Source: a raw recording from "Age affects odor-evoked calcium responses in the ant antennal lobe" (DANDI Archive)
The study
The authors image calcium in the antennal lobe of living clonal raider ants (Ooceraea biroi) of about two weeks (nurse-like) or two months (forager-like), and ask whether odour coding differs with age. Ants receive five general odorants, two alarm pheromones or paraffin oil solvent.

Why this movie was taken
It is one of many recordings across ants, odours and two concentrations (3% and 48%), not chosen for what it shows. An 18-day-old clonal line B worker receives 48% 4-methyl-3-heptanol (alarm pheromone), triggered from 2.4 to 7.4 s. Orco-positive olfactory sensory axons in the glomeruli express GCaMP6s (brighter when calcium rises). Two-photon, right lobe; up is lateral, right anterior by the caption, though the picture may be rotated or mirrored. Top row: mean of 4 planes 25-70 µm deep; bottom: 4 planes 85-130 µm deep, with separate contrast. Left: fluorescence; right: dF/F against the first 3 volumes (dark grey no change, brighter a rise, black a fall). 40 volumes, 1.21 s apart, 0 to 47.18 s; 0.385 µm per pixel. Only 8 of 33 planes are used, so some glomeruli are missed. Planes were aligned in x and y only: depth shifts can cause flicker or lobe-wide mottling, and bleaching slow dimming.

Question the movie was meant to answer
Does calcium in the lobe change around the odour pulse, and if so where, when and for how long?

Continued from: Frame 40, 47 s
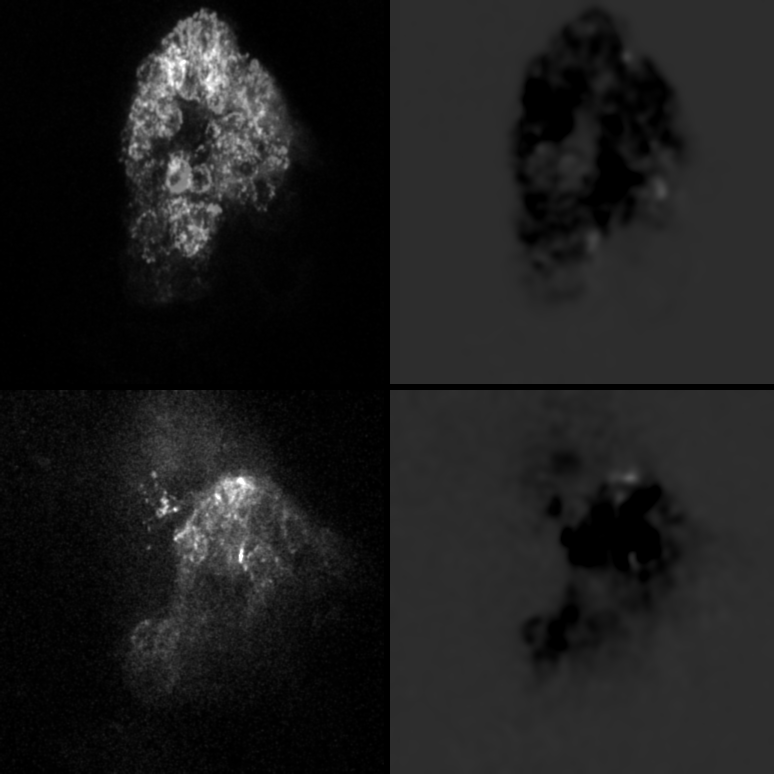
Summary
Orco-positive sensory axons carry odour information from the antenna into glomeruli, where GCaMP6s reports calcium entering their terminals. At 0 to 2 s the terminals were near baseline, apart from a patch at the medial end of the shallow neuropil that changed with tissue outline. During the 2.4 to 7.4 s pheromone pulse, no whole glomerulus showed a sustained rise. A patch about 4 µm across on the deep cluster's anteromedial flank began to brighten at 7 s, doubled by 8 s, stayed high to about 17 s and was near baseline by 29 s. A faint medial shallow brightening from about 6 to 13 s peaked near 10 s but changed shape.

Between 13 and 17 s the deep glomerular pattern changed abruptly and the anteromedial shallow margin receded. The main deep cluster darkened at 16 s, redistributed its signal at 17 s and dimmed further from 18 s. The shallow pattern departed most at 17 to 19 s and had largely returned by about 27 s; the deep one had not by 47 s. Distant regions brightened and dimmed together at 22 to 28 s and 42 to 46 s while rings sharpened, blurred or disappeared. Recurrent depth movement explains this better than widespread inhibition. Shallow dimming of about 20% also occurred when the same ant received ethanol, so it is not specific to the pheromone; the 30% fall in the deep cluster was larger here.

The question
The movie answers the question partly. Fluorescence changes around the pulse, but I cannot assign a convincing calcium response to any glomerulus. A strong response would probably have shown: ethylpyrazine given to the same ant raised the signal of a deep glomerulus by about two thirds, starting within about 2 s of the trigger. The best candidate is the small deep flank patch, which is compact, lasts about 10 s at high level and has no counterpart at the matching place with ethanol or ethylpyrazine. Against it, it starts about 5 s after the trigger, lies at a margin, and rises and falls with separated patches elsewhere. The medial brightening from 6 to 13 s is weaker still, and the spot on the deep cluster's posterior edge starts only after the pulse. Later changes accompany altered outlines and are probably displacement. A weak response, inhibition or activity in unsampled planes remains possible, so this does not show that the ant failed to detect the pheromone; antennae of this species respond to it electrically (PMC9941220).

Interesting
1. Several glomeruli have a brighter rim than centre, such as the small shallow one beside the dark core, clearest late in the recording, whereas its rounded neighbour looks more filled. Sensory terminals may occupy different glomerular layers, as in honeybees, where many concentrate in the outer layer. I am moderately sure of the rims but unsure about types, because sectioning depth matters. High-resolution stacks with synaptic and projection-neuron labels would test this.

2. The deep planes shifted abruptly at 13 to 17 s and the brain kept moving. The pheromone might have triggered muscle activity or haemolymph pumping, but the largest single shallow rearrangement came at 1 to 2 s, before odour arrival, so movement did not need the odour. Repeated odour and solvent trials with muscle recordings and a calcium-independent marker would test a link.

3. The anterior shallow spot grows steadily from about 20 s and doubles by 46 s, while the deep cluster's lateral rim brightens from about 35 s and fluctuates with the cluster. They could mark slow or spontaneous input, but displacement is likelier, especially for the rim. Longer baselines and three-dimensional motion correction would separate these.

